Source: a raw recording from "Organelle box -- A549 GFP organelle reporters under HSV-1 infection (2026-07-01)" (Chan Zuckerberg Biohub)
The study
Live A549 human lung adenocarcinoma cells, each well carrying one GFP-tagged organelle marker, are left uninfected or infected with mCherry-tagged herpes simplex virus 1 (HSV-1) at MOI 3 and imaged on a spinning-disk confocal every 3 h.

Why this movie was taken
It is one of 9 uninfected control fields (well A2) for the marker H2BC21, for comparison with 16 infected fields (well B2). It was not chosen for what it shows and may be uneventful. Top left: GFP-H2BC21 (chromatin), a maximum projection that may not span the cells' whole depth. Top right: label-free phase, one plane. Bottom left: the mCherry channel for the virus, which fills infected cells, one plane; no virus was given here. Bottom right: Hoechst (DNA), one plane. Seven frames, at 0, 3, 6, 9, 12, 15 and 18 h after virus was added to the infected wells; 0.351 µm per pixel. Contrast is fixed, with gamma 0.7 for fluorescence; the brightest parts can saturate. Bleaching, drift and focus are not corrected. Cells can move, divide or detach unseen between frames. Fields of one well may overlap and are not independent replicates.

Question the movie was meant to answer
Without virus, what do the cells, their nuclei and the chromatin marker do over 18 h, as a baseline for the infected wells?

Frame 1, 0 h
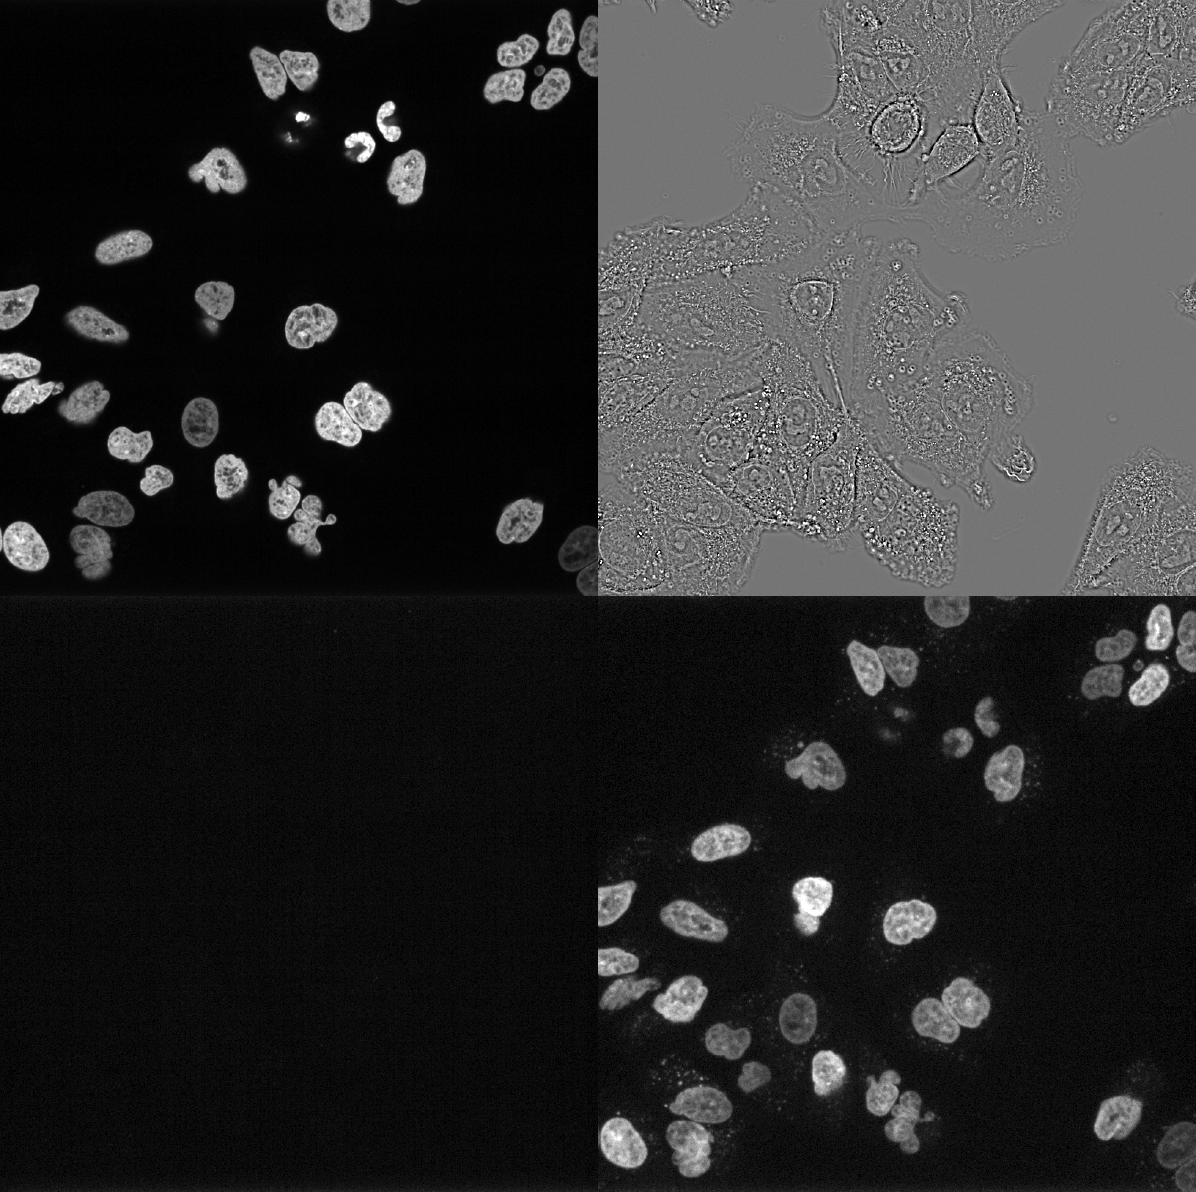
These A549 cells package their DNA around histone octamers, and GFP-tagged H2BC21, an H2B histone, marks that chromatin while Hoechst marks the DNA directly. In interphase the chromatin is spread through the nucleus and leaves gaps at nucleoli; in mitosis it condenses and is divided between daughters. In other work, HSV-1 builds replication compartments that push host chromatin to the nuclear edge (PMC6832731), so this virus-free well shows how much nuclei change through growth, division and death alone.

The cells now sit in spread, flat islands with open substrate, about a third of the field, to grow into, and the mCherry channel is empty, as expected. Most nuclei are in interphase, with textured H2B and dark nucleolar holes. Two neighbouring small cells hold compact, curved, very bright chromatin, probably sisters just leaving mitosis. Beside them, a rounded cell anchored by radiating fibres shows only small bright chromatin pieces; it may be mitotic with its chromosomes mostly outside the imaged depth, or dying.

Several nuclei are already lobed or budded, most strikingly a neighbouring pair, and a small separate chromatin body, probably a micronucleus, lies in the upper right-hand island; all probably reflect earlier segregation errors in this aneuploid cancer line. H2B signal does not track Hoechst from cell to cell. Mean Hoechst varies about fourfold, more than a doubling of DNA explains, so dye retention and focus as well as tag level probably differ between cells. Irregular shape and uneven brightness therefore belong to the baseline.

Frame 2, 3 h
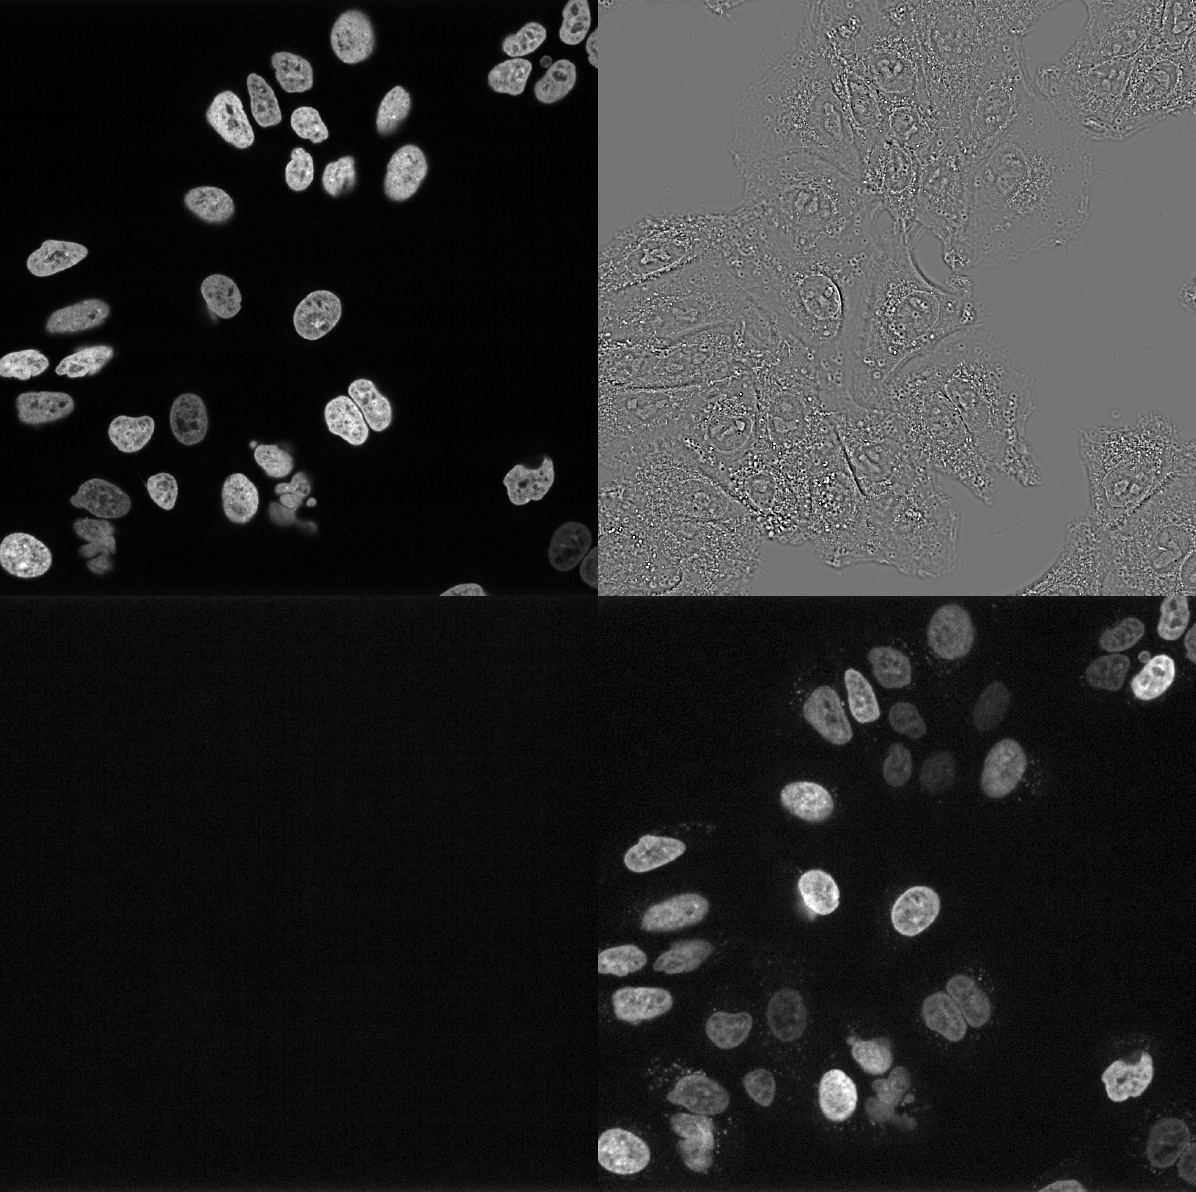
Two cells at the top of the main island have completed mitosis and entered interphase. The two bright, compact sister chromatin masses are gone, and small nuclei with evenly textured H2B lie nearby. The rounded cell has also gone, and another small pair sits near its place in flattened cells, though the divisions themselves fell between frames. This makes the rounded cell most likely mitotic, with its chromosomes largely outside the imaged depth, rather than dying. All four daughters hold only about a fifth to a third of the typical nuclear Hoechst signal while their H2B is strong. That is less than unreplicated G1 genomes alone predict, so these cells probably also hold less dye. Hoechst has dimmed across the field since 0 h while H2B has barely changed, so its brightness is a poor measure of cell-cycle stage here.

Several interphase nuclei have become smoother: a deeply folded one in the central island is now oval. Spreading cells probably stretch the envelope taut through cytoskeletal pull, although nuclear rotation could also hide folds. The budded pair below keeps its lobes, so some deformities are stable. The upper island has pushed toward its neighbours, narrowing the open gaps. The virus channel remains empty, so all this remodelling is baseline.

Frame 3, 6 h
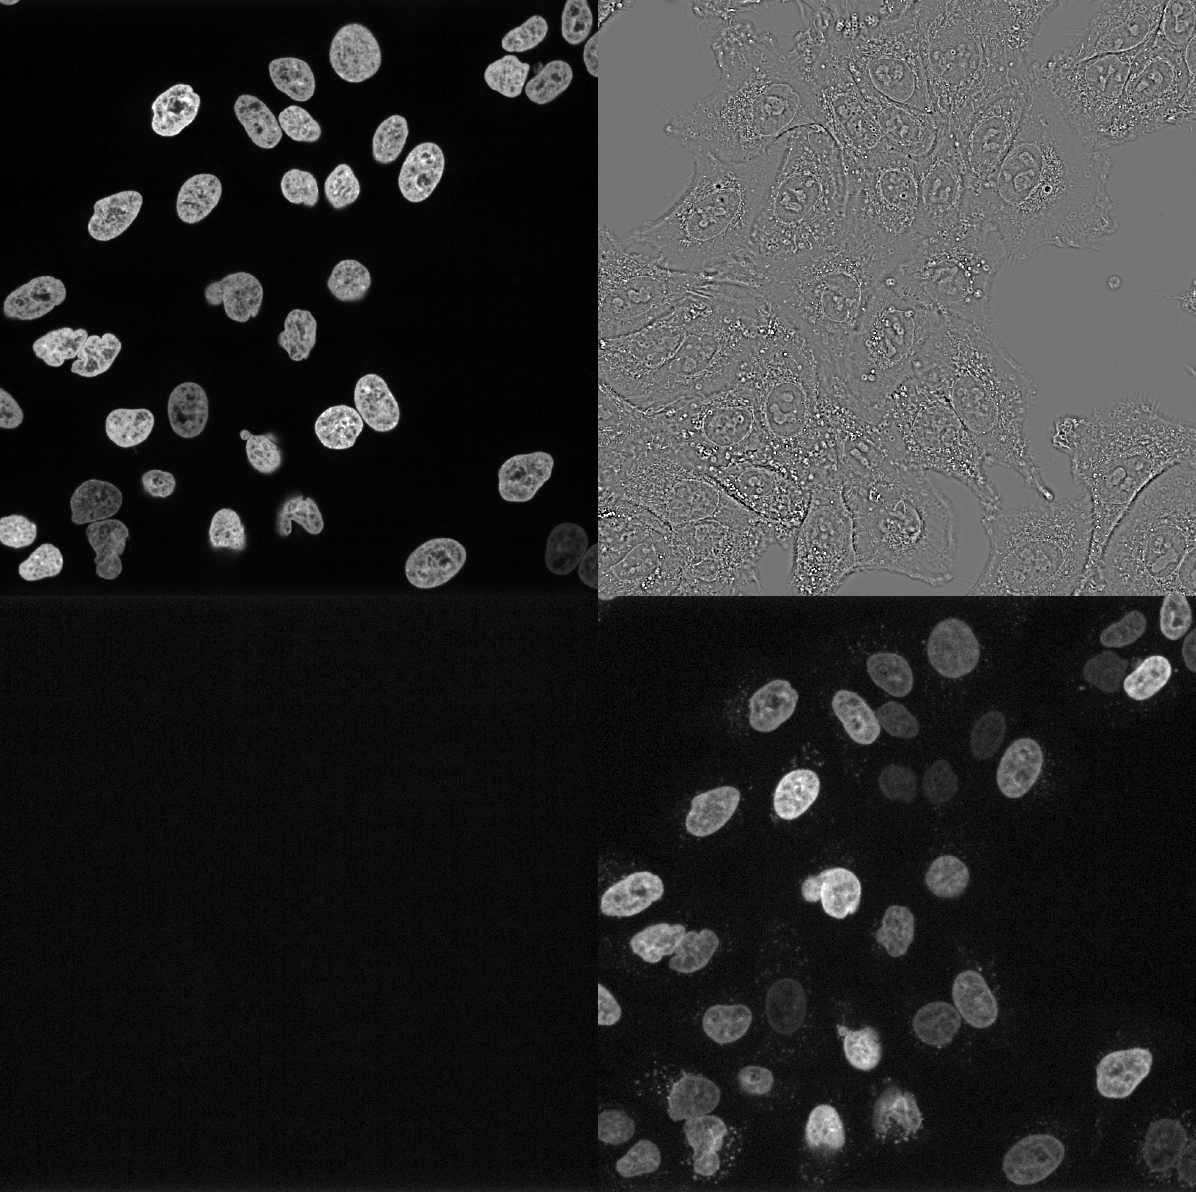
Two more cells have divided. The large nucleus low in the left cluster and the one beside the central gap, both large and Hoechst-rich at 3 h and so probably in G2, are each replaced by two smaller, dimmer nuclei whose H2B is already decondensed. Condensation, segregation and envelope reassembly thus fitted between frames. The small daughters seen at 3 h are dimmer still, holding about a fifth to a third of the typical Hoechst signal; they may be in G1, but dye loss must contribute as well.

Nuclear shape changes in both directions, although on balance nuclei are smoother than at 0 h. The notched nucleus in the right-hand island is now oval, but two nuclei at the left have come together and are deeply folded. The fragmented nucleus below has become a horseshoe. Changing cytoskeletal load, crowding and rotation probably all contribute; a bud now clear on a central nucleus was faintly visible out of focus earlier.

Upper-island cells have crawled outward behind broad protrusions, and the slit toward the middle island has closed. The virus channel stays empty, so folding, budding and migration need no virus.

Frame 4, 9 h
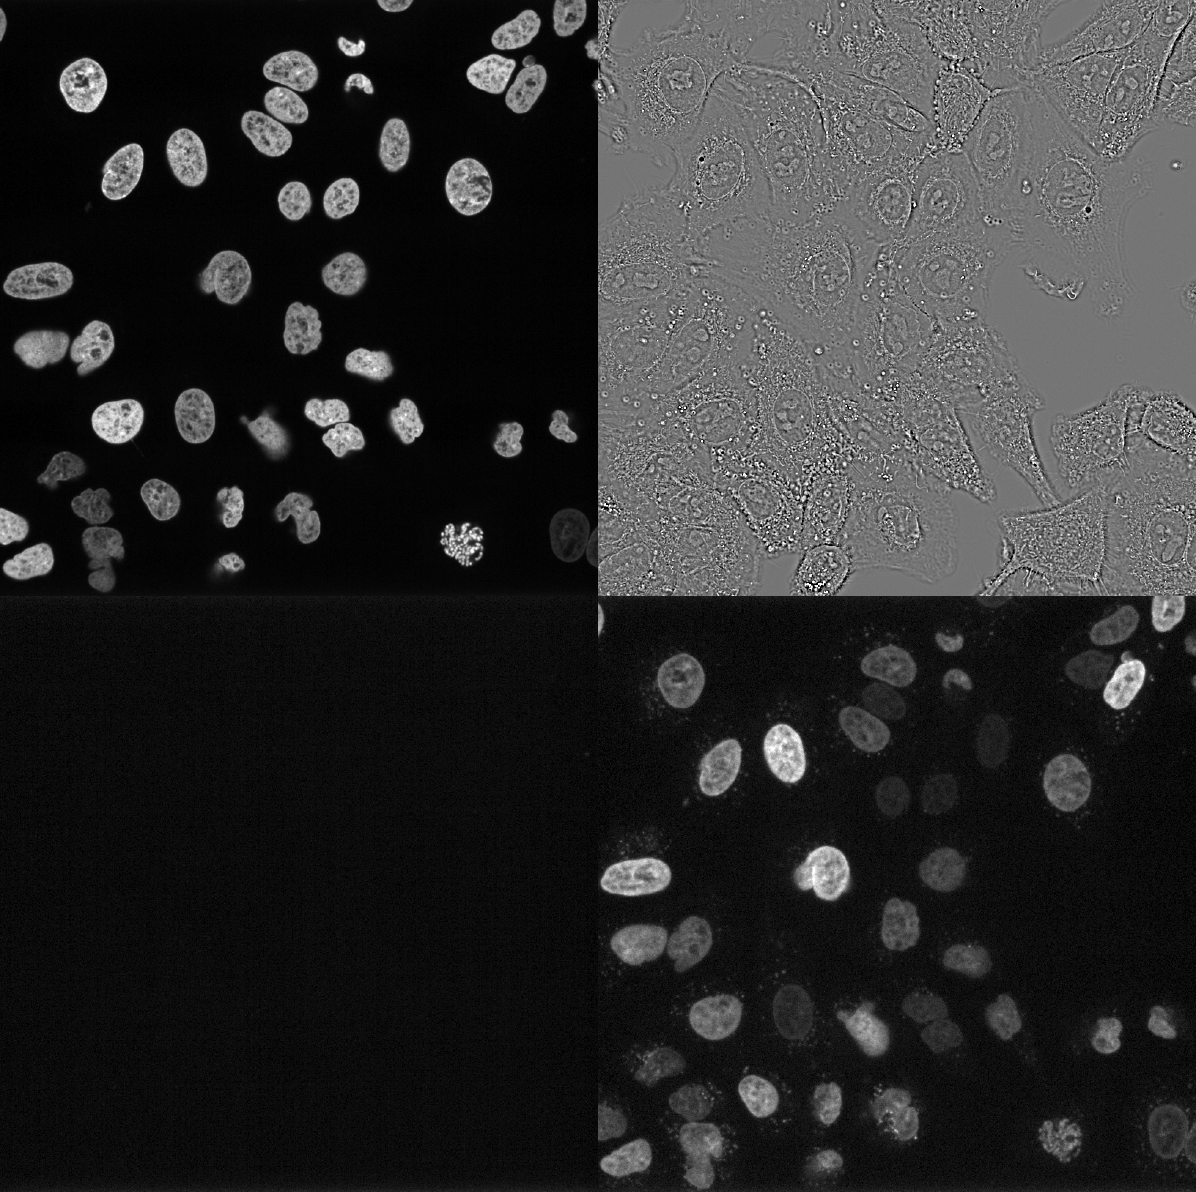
Division now dominates this virus-free field. Near the lower edge of the open gap, a large interphase nucleus has resolved into separate condensed chromosomes, very bright in H2B. Their Hoechst is concentrated on the same chromosomes but only near the field's average, as this cell holds little dye. This is late prophase or prometaphase, as condensin compacts replicated DNA before segregation. Its cell has drawn in its margins. At the top of the main island, a large nucleus has become two small, curved, bright sister masses, caught in telophase or very early G1.

At least five other nuclei have probably each been replaced by two smaller daughters: both of a touching pair left of the gap, one right of it, one low in the main island, and a nucleus with weak H2B at the lower left. Daughters mostly hold about half their parent's Hoechst or less. Many are lobed, whereas the central daughters seen lumpy at 6 h are now smooth ovals. Young nuclei thus probably start lobed as envelope reforms around uneven chromatin, then round up through import and growth. The horseshoe nucleus and a low budded one stay deformed, so not all lobing is transient. The virus channel remains empty: condensed or crumpled chromatin here is normal cycling.

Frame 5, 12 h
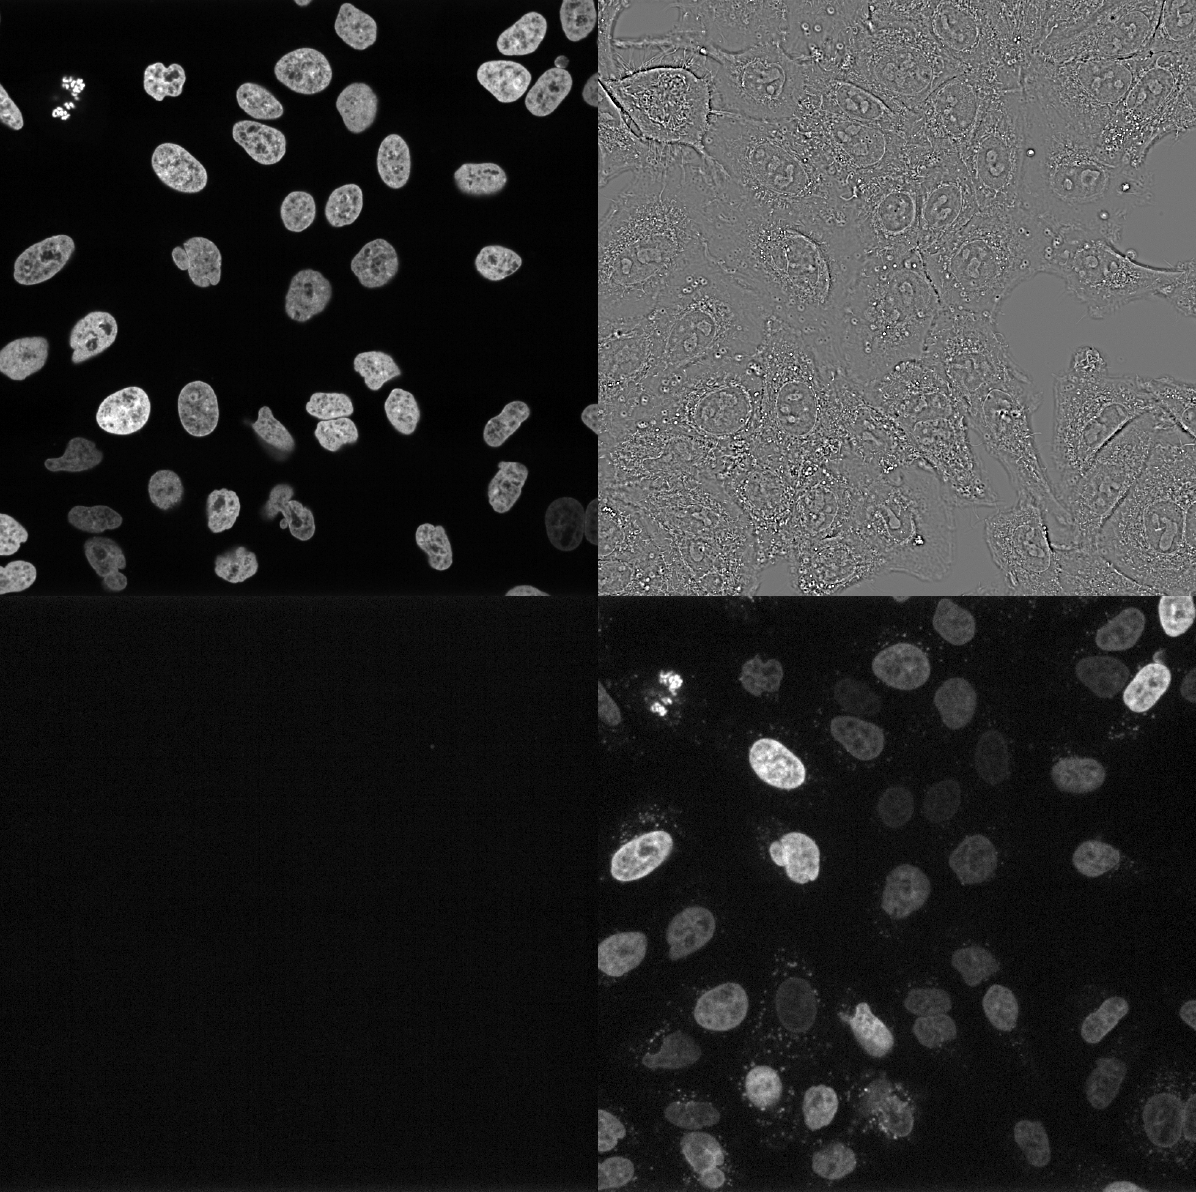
Divisions are completing and their daughters are rebuilding interphase nuclei. The two curved telophase masses at the top of the main island have swollen into well-separated ovals with textured H2B, as chromatin decondenses and import enlarges the nucleus. The large nucleus beside the gap is replaced by two smaller ones in separate cells, each holding half its Hoechst, as expected when a replicated genome is shared equally. The prometaphase chromosomes are gone; two nearby interphase nuclei, each with a little under half their Hoechst, are probably the daughters.

At the upper left, a cell with drawn-in margins now holds two clusters of intensely condensed H2B and Hoechst. It is probably mitotic and partly outside the imaged depth, like the rounded cell at 0 h, though apoptosis is possible. The lobed, Hoechst-dim nucleus beside it and a similar one at the field's edge are probably daughters of the large, strongly H2B-labelled nucleus that lay there at 9 h, now separated by the condensed cell.

Several lobed nuclei seen at 9 h are now smoother, supporting post-mitotic rounding. The horseshoe and low budded nuclei remain misshapen. The virus channel stays essentially empty.

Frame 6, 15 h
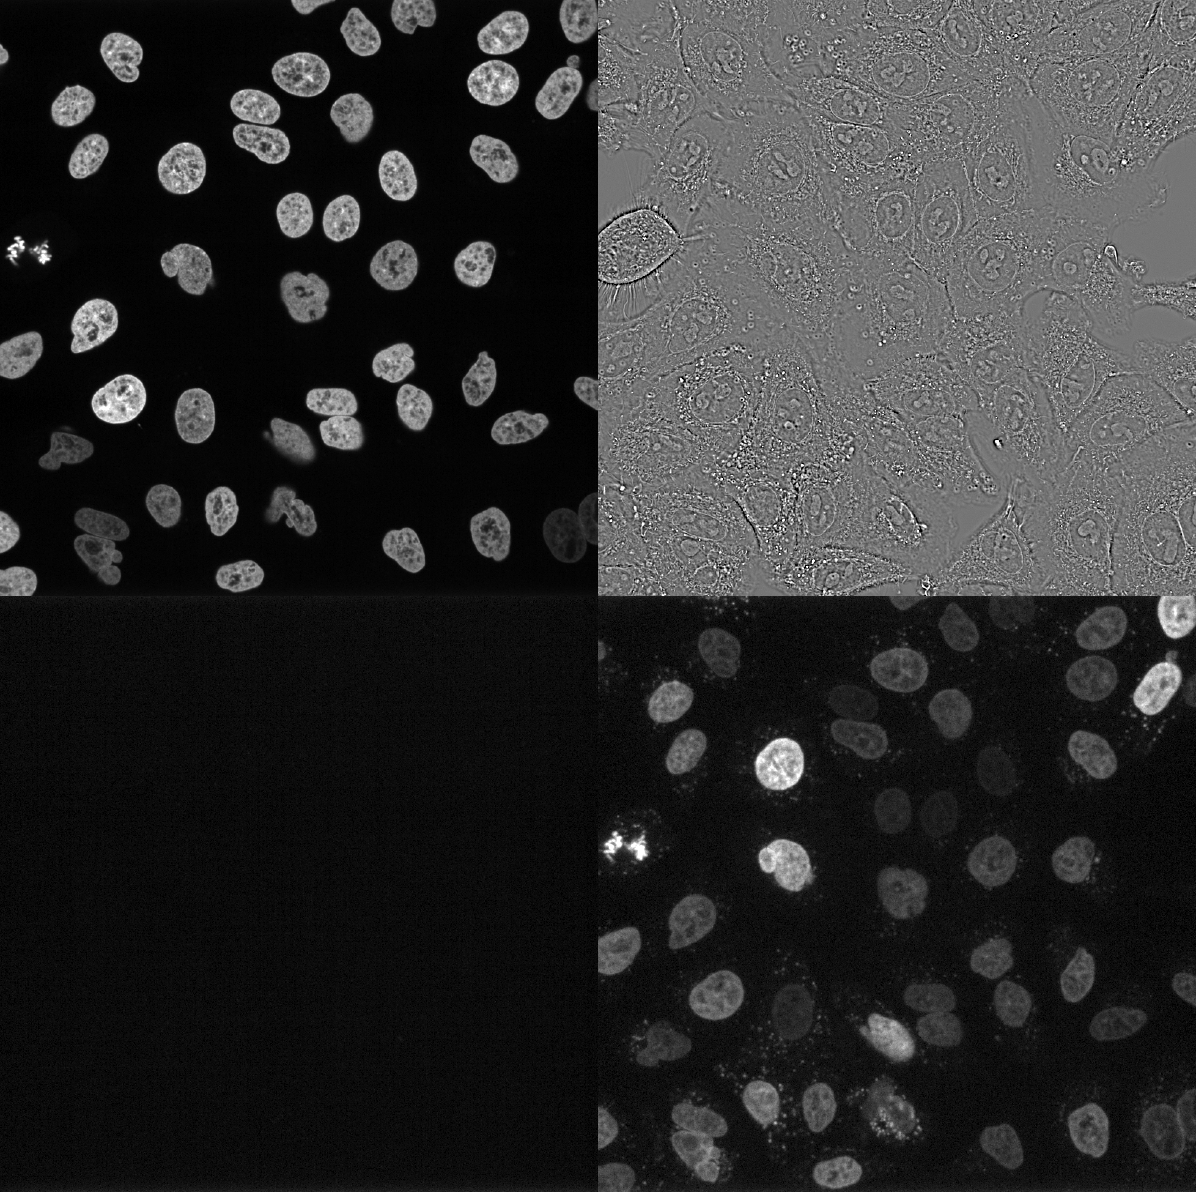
The ambiguous condensed cell from 12 h was probably mitotic rather than apoptotic: its two chromatin clusters are gone, and two similar, small interphase nuclei with textured H2B now lie there in flattened cells. Further down the left edge another cell has entered mitosis. Its large, Hoechst-bright oval nucleus, probably in G2, is now two neighbouring groups of intensely condensed chromosomes in a rounded cell held by retraction fibres. This could be anaphase, or a prometaphase array only partly within the imaged depth; no furrow is visible.

Several lobed nuclei, including those low in the main island, have become smoother, further supporting post-mitotic rounding. The horseshoe, the low budded nucleus and the Hoechst-bright budded one stay deformed, and a central nucleus has gained notches, so not all deformation resolves with time.

Right-hand cells have probably crawled into the open gap, which has narrowed sharply, carrying their nuclei with them. The virus channel remains empty.

